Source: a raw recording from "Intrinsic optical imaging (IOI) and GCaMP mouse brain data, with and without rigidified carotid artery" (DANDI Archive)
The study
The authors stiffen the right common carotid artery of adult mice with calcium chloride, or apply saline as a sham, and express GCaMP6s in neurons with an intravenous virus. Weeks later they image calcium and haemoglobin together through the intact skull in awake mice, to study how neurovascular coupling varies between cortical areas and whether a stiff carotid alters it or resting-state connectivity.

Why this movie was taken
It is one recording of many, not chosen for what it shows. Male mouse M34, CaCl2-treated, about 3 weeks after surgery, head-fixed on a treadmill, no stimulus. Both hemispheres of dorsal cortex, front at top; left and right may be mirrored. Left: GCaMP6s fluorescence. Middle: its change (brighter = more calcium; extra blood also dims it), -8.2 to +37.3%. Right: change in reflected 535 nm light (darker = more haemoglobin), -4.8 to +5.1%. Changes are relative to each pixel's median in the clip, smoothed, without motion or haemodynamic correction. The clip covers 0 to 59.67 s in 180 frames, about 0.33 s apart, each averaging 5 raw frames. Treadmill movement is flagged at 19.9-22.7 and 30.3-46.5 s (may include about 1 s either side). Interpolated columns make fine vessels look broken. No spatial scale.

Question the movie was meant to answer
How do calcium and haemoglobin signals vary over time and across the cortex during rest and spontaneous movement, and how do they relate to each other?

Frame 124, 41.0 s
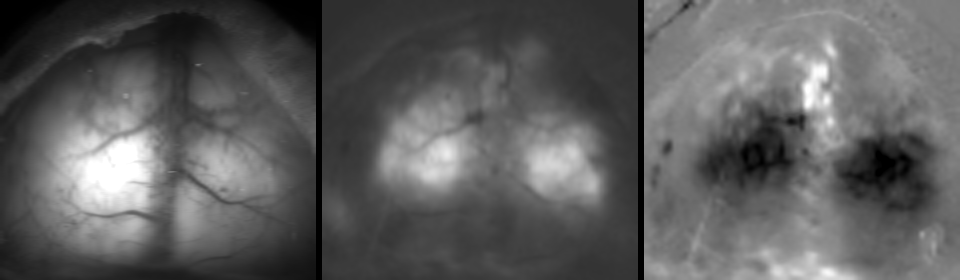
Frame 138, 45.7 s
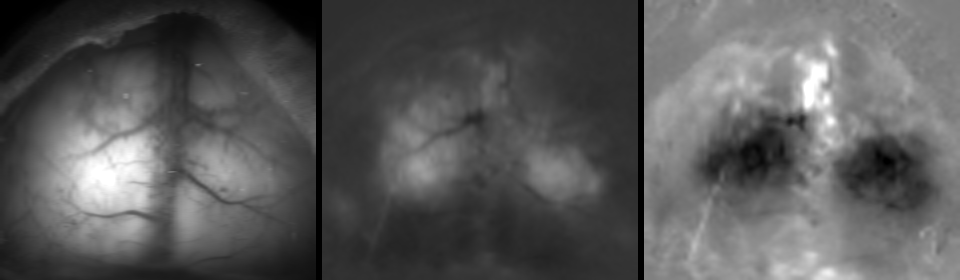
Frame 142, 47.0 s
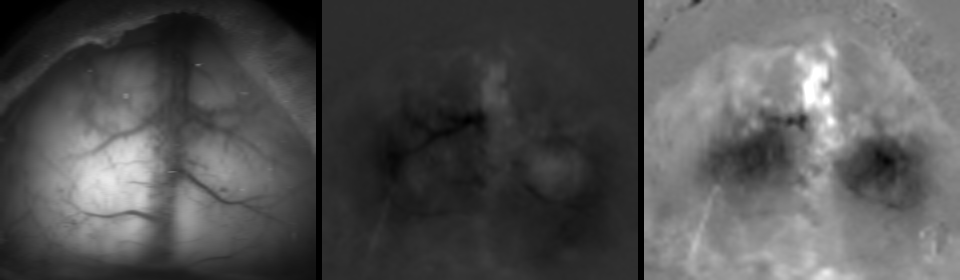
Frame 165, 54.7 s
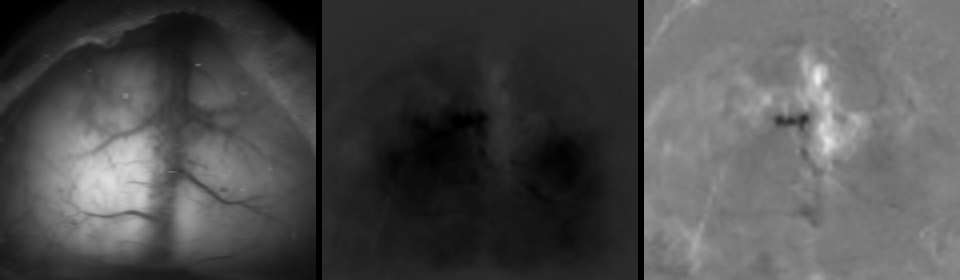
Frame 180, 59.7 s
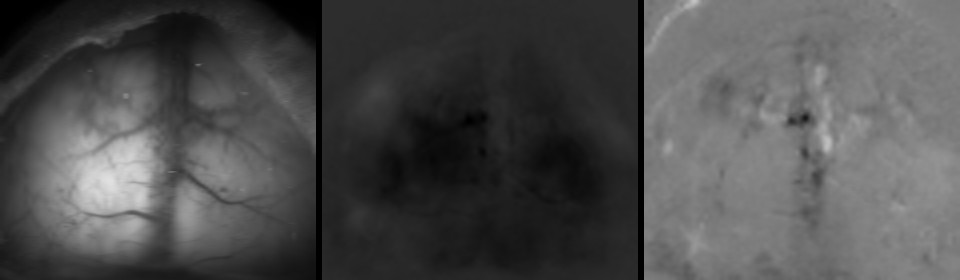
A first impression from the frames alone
Parietal calcium stays below its pre-run level for over ten seconds, confined to the territory that had been active. Seen: after the run, paired parietal patches fall 5 to 8% below median and stay there to the end. Their outlines match the earlier active patches, while the posterior midline between them is spared at 49-51 s. Parietal haemoglobin is near median by about 57 s, so absorption explains only about a point. Established: GCaMP6s decay cannot produce a lasting undershoot. Inference: local adaptation, persistent inhibition or lost tonic drive. Activity-dependent fluorophore bleaching or a local pH or flavoprotein change in the same territory is also possible. A sham mouse reportedly dips too, so carotid stiffening is not required.

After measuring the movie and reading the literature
After a long run, active cortex stays dim
In one mouse, after a single 16-second run, the fluorescence that reports nerve-cell calcium fell about 5-7% below its pre-run level in the two patches that had been busiest and stayed low for at least 12 seconds; extra blood explains only part of it, the cause is untested, and a second mouse showed it only weakly.

The tests that would settle the cause, a GFP or isosbestic control, oxygenation from the red channel, spiking, and more runs, are not available here. What follows is one long run in one mouse, with one sham for comparison.

After its 16 s run, M34's most active cortex does not simply return to rest. Fluorescence in both run patches (2 of 2) falls about 5% below the pre-run level, 6-7% in their medial parts, within two seconds, and stays there to the end of the clip. The raw panel agrees, the image has not moved, and skull and non-cortex hardly change at onset. They do drift down about 1% late. Every post-run frame in the most active fifth lies below every pre-run frame. The one short run left only about half a percent. The drop is real.

'Confined' is too strong. Posterior cortex falls 3-5%, the spared midline joins by the end, and 29% of inactive pixels are more than 2% down after correction. The territory-specific excess is 2.3-3.8 points.

Blood explains part. Vessel patterns calibrate contamination at 1.0-1.4% per 1% reflectance; correction leaves 3.5-4.7% in the patches, and a coefficient of 6-11 would be needed to abolish it. Ordinary bleaching is too slow, but a calcium-dependent photophysical change is not excluded.

The sham repeats it weakly. One of its two run patches dips clearly at once; the other does not. Its later decline is mostly cortex-wide, its excess over inactive cortex is at most 2.5 points after correction, and its map does not follow run activity. One spontaneous event in its right territory keeps full size on the lowered floor, but events are fewer after the run in both mice, so lowered baseline and reduced activity cannot be separated.

The source paper describes a brief undershoot after spontaneous peaks, over within 5 s, but discards movement frames and normalises by slow content, so this plateau would probably not survive its pipeline. The nearest result is post-stimulation depression of GCaMP6s in mouse visual cortex, which survives haemodynamic correction, matches the extent of activation and appears in single cell bodies. Left as new are a natural run, both hemispheres, and no recovery within 12 s.

I judge it a probable new case of a known kind, with mixed cellular, vascular and brain-state contributions whose cause is untested.

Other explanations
1. Haemodynamics alone (about 17%). FOR: Hb still raised early; 535 nm alone cannot see oxygenation, and prolonged hyperoxygenation is reported during such depression (PMC11002944); a coefficient of 3 would cut the early left medial deficit to 0.7%. AGAINST: measured coefficient 1.0-1.4; 5.8-10.7 needed; fluorescence barely recovers as Hb does. Oxygenation effect about 1% from remembered spectra (estimate, not a test).
2. Activity-dependent bleaching, dark state or other fluorophore change (about 13%). FOR: no recovery; larger after the longer run. AGAINST: quiet drift too small for a 25% brighter 16 s to bleach 5%; left and right medial ROIs differ 1.45-fold in brightness but have similar deficits; sham map does not follow run activity. Calcium-dependent photoswitching not excluded.
3. Brain-state settling, unrelated to local history (about 12%). FOR: late cortex-wide decline in both mice, fewer events, sham mostly global. AGAINST: in M34 onset at run end and a 2.3-3.8 point corrected excess in both patches.
4. pH or flavoprotein change (about 8%). FOR: local and slow. AGAINST: PMC12119086 argues a 0.1 pH shift is negligible for GFP above pH 7, though GCaMP is more pH sensitive (established knowledge).

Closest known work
PMC11002944 (opened in parts): nearest. Thy1-GCaMP6s widefield and two-photon; after 10 s microstimulation or visual stimulation calcium dips below baseline over a similar extent to the activation, survives haemodynamic correction (5 of 8 mice show depression), is almost ten times smaller than activation and lasts several seconds or more, with raised oxyhaemoglobin. Left as new: a spontaneous run rather than a stimulus, both hemispheres, and no recovery within 12 s, in one mouse and one run.
PMC11792086 (opened in parts): short undershoot after spontaneous peaks; running excluded.
PMC5003860 (opened in parts): uncorrected widefield GCaMP dips below baseline during a 5 s whisker stimulus and this vanishes on correction; the artefact alternative.
PMC12119086 (opened in parts): GFP changes with locomotion by occlusion; pH discussion.
PMC12604857 (abstract only): post-stimulus undershoot of blood volume, not calcium.

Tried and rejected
Display scaling or clipping: rejected, raw fluorescence agrees (r = 1.00); 19% of left medial pixels at the display floor underestimates depth. Excerpting and averaging: the median reference includes the run, but subtracting the pre-run level removes that; 5-frame averaging and column interpolation cannot make a 12 s offset. The excerpt does hide recovery and any later drift. Motion: at most 0.06 px. Lamp drift: at most 0.5% at onset, 1.0-1.3% late, so not fully excluded late. Haemoglobin-only: rejected with the measured coefficient. Strict confinement and strict proportionality: not supported. Not testable: recovery, GFP control, spikes, red channel, other runs.

